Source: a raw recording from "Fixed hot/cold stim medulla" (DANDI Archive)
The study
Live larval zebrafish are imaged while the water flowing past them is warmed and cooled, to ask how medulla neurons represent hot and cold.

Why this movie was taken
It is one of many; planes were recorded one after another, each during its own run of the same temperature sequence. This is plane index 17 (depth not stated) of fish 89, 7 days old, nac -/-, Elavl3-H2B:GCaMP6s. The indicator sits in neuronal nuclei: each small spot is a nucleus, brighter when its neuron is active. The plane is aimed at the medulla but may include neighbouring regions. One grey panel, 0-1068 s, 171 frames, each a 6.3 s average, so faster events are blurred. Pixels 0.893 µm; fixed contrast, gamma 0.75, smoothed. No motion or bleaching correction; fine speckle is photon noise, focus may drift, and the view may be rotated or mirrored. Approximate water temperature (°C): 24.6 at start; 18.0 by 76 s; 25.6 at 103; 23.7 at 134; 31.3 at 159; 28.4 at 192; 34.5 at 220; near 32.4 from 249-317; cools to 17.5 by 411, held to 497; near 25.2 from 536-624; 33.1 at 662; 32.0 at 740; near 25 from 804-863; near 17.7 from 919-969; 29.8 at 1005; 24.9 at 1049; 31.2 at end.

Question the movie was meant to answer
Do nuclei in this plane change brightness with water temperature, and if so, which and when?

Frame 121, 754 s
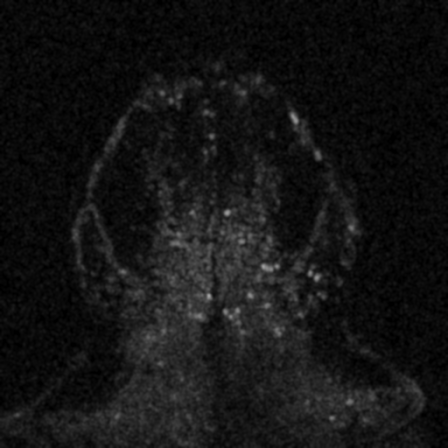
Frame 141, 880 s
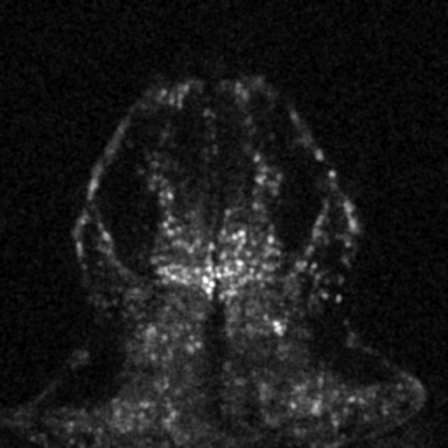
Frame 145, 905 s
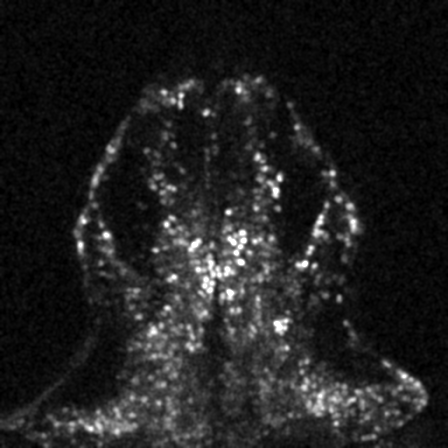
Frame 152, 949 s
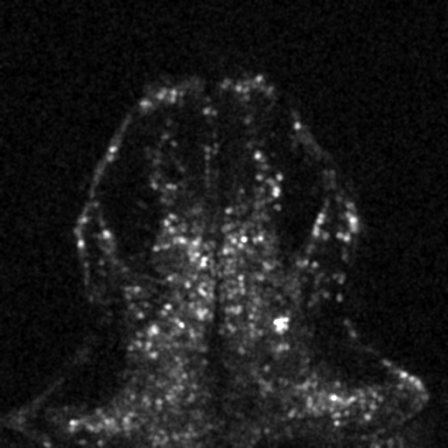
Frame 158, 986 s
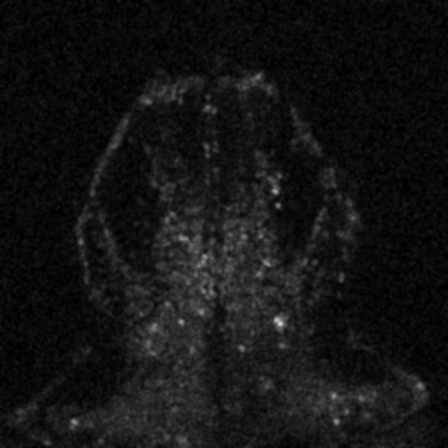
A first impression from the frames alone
A similar cooling recruits most nuclei only below about 24 °C: rate gated by absolute level. Seen in frames: cooling from 32 to 25 °C (about 740-804 s) leaves most nuclei quiet at 792 and 823 s apart from the lateral cluster. The first cooling, 24.6 to 18 °C by 76 s, recruits nearly everything. From the listed temperatures the mean rates are similar, about 0.11 and 0.09 °C/s. In the second cooling from 32 °C, the cluster dominates at 364 s (about 25 °C) and the wide population appears at 377 s (about 23 °C). The mild final cooling from 29.8 to 24.9 °C also recruits few. Inference: most neurons need both falling or recent cooling and water below roughly 21-24 °C, since they also fade in steady cold. This weakens my notes' view that falling temperature, or coolness relative to recent heat, is the main drive. Cold-activated receptor input with a threshold, followed by adaptation, would produce it.

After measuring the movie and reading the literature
Most neurons in one hindbrain plane need cold
In one hindbrain plane of a young zebrafish, cooling the water from 32 to 25 °C activated 31 of 465 neurons, whereas an almost equal cooling from 25 to 18 °C activated 368 of 465, and the response then faded although the water stayed cold.

The decisive experiment, equal ramps from several starting temperatures in mixed order with behaviour recorded, is not in these data: each movie has one mild and one cold-ending 7 °C cooling, always in that order. Within that limit the observation is real. Cooling from 32 to 25.2 °C recruited 31 of 465 nuclei; cooling from 24.8 to 17.7 °C at a similar rate recruited 368. Nuclei chosen only from warm frames give 26 and 331 of 505, so the result is not made by picking cells bright in cold. Frame averaging blurs onset by at most about 1 °C, and saturation would shrink the contrast.

That pair excludes rate alone, or size of the fall alone, as the main driver in this plane. Level alone also fails, because activity falls from 5.96 to 0.76 dF/F during about 75 s of steady cold. Models joining level with adaptation or rate predicted the held-out last cooling better than rate models in 278 of 369 cold nuclei, and the held-out mild cooling in 339 of 369.

Several results limit the reader's wording. A threshold is not shown: undoing a cube-law indicator response makes the long ramp nearly linear, 0.44 of its end value at mid-ramp. Onset moves from 20.3 to 22.9 °C and is highest in the fastest ramp, and at about 25 °C the faster ramp had recruited 19% of cold cells against 8%. Rate or history therefore matters as well. Adaptation of a level signal and multiplication by rate cannot be told apart (135 and 136 nuclei). In planes 5 and 0 the rate family is the largest group when the last cooling is held out.

Focus is not the cause. A recurring movement-like event adds to one onset, but 136 cells that ignore it behave alike; cold-evoked struggling remains untested.

The contrast is clear in two other movies, one of them another fish, weaker in two more planes of this fish, and reversed in fish 71, which was cooled less. "Most nuclei" holds for this plane, not for the medulla. An early minority above 25 °C repeats: 26 of 64 early cold cells respond in the mild cooling against 2 of 271 later ones, though onset ranks over all cells repeat poorly.

No source paper was found. The nearest opened paper, on mouse lamina I neurons, reports a 23 °C mean cold threshold, end-temperature coding irrespective of baseline, and adaptation (PMC8374708). This is a fish hindbrain case of that known kind; receptor, site and mechanism are untested.

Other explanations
1. Rate or coolness relative to recent heat alone: about 0.05 as the main driver in this plane (C3 against C4), but it is the largest group in z5 and z0 with C4 held out.

2. Level alone: about 0.03. It predicts the quiet of C3 very well (RMSE 0.12; best for 146/369 nuclei with C3 held out) but cannot give the fading in steady cold.

3. Level with adaptation versus rate times level: not separable (z13 0.60 and 0.58, fish 85 0.60 and 0.57; a check: 135 and 136 of 369 main-plane nuclei). Both count as the chosen family.

4. Indicator supralinearity making a smooth level response look gated: likely contributes and is not excluded (about 0.4 for the sharpness). It cannot by itself make C3 and C4 differ. Slower calcium removal in cold is not excluded as a contribution; fading in steady cold argues against it as the sole cause.

5. Wrong focal plane at 740-863 s: about 0.02. Image structure correlates at 0.87 from late C3 to the hold, y drift is uncorrelated with activity (-0.02), and nuclei light up about 17 s after the hold ends.

6. Movement or arousal: about 0.1. Behaviour was not in the movie. A repeated event (547 and 609 s, r=0.73) contributes to the C4 onset at 880-886 s; it is unrelated to the cold pattern (r=0.07), and 136 event-poor cold cells show C3 0.09-0.20 and C4 0.96. Cold-evoked struggling would escape this test.

7. Order or history (C3 always before C4, 60 s hold between): about 0.1, untestable here.

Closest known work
PMC8374708 (opened by passages), the nearest: mouse lamina I projection neurons. Same: mean cold threshold 23±5 °C, recruitment and size set by end temperature irrespective of baseline or amount of change, and decline in stable cold. Different: anaesthetised mouse spinal cord, ramps of 0.2-2.5 °C/s, no effect of rate on response size. Left as new: the species, a mixed hindbrain population, slow flow ramps, and differences between planes.

PMC9358291 (opened by passages): Drosophila larval class III cold nociceptors. Same: cold activation with inactivation, and a rate-dependent peak. Different: primary sensory neurons; a slow ramp near -0.1 °C/s gave no distinct peak.

PMC4591370 (not opened, search abstract): model of cold nerve terminals with static and dynamic responses.

PMC8996001 (not opened, search abstract): hypothermia as larval zebrafish anaesthetic; a different question.

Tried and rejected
Half-maximum onsets per nucleus (19.5, 19.9, 19.5 °C) were dropped as proof of a fixed threshold: the ramps end at similar temperatures, which biases them to agree, and their ranks repeat poorly. C5 carries little weight, because it follows steady cold by under a minute with a sagging baseline. A 'non-responding' control set contained hot-active cells and was dropped; six nuclei first taken as the lateral cluster were in the wrong place. No simple front-to-back rule for gated cells was found in z17 or z13.

Could processing produce the result? Averaging 15 raw frames blurs onset by up to about 1 °C at these rates but cannot hide a lasting response. Single-plane imaging limits which cells are seen. Gamma was inverted before measurement; up to 1% of pixels saturate in the cold peak, which would shrink, not create, the difference. Picking nuclei from warm frames lowers C4 to 331/505 but keeps C3 at 26/505. The excerpt covers nearly the whole recording. Stimulus times are knots of a piecewise description, so onsets carry about 0.5-1 °C uncertainty (inference).

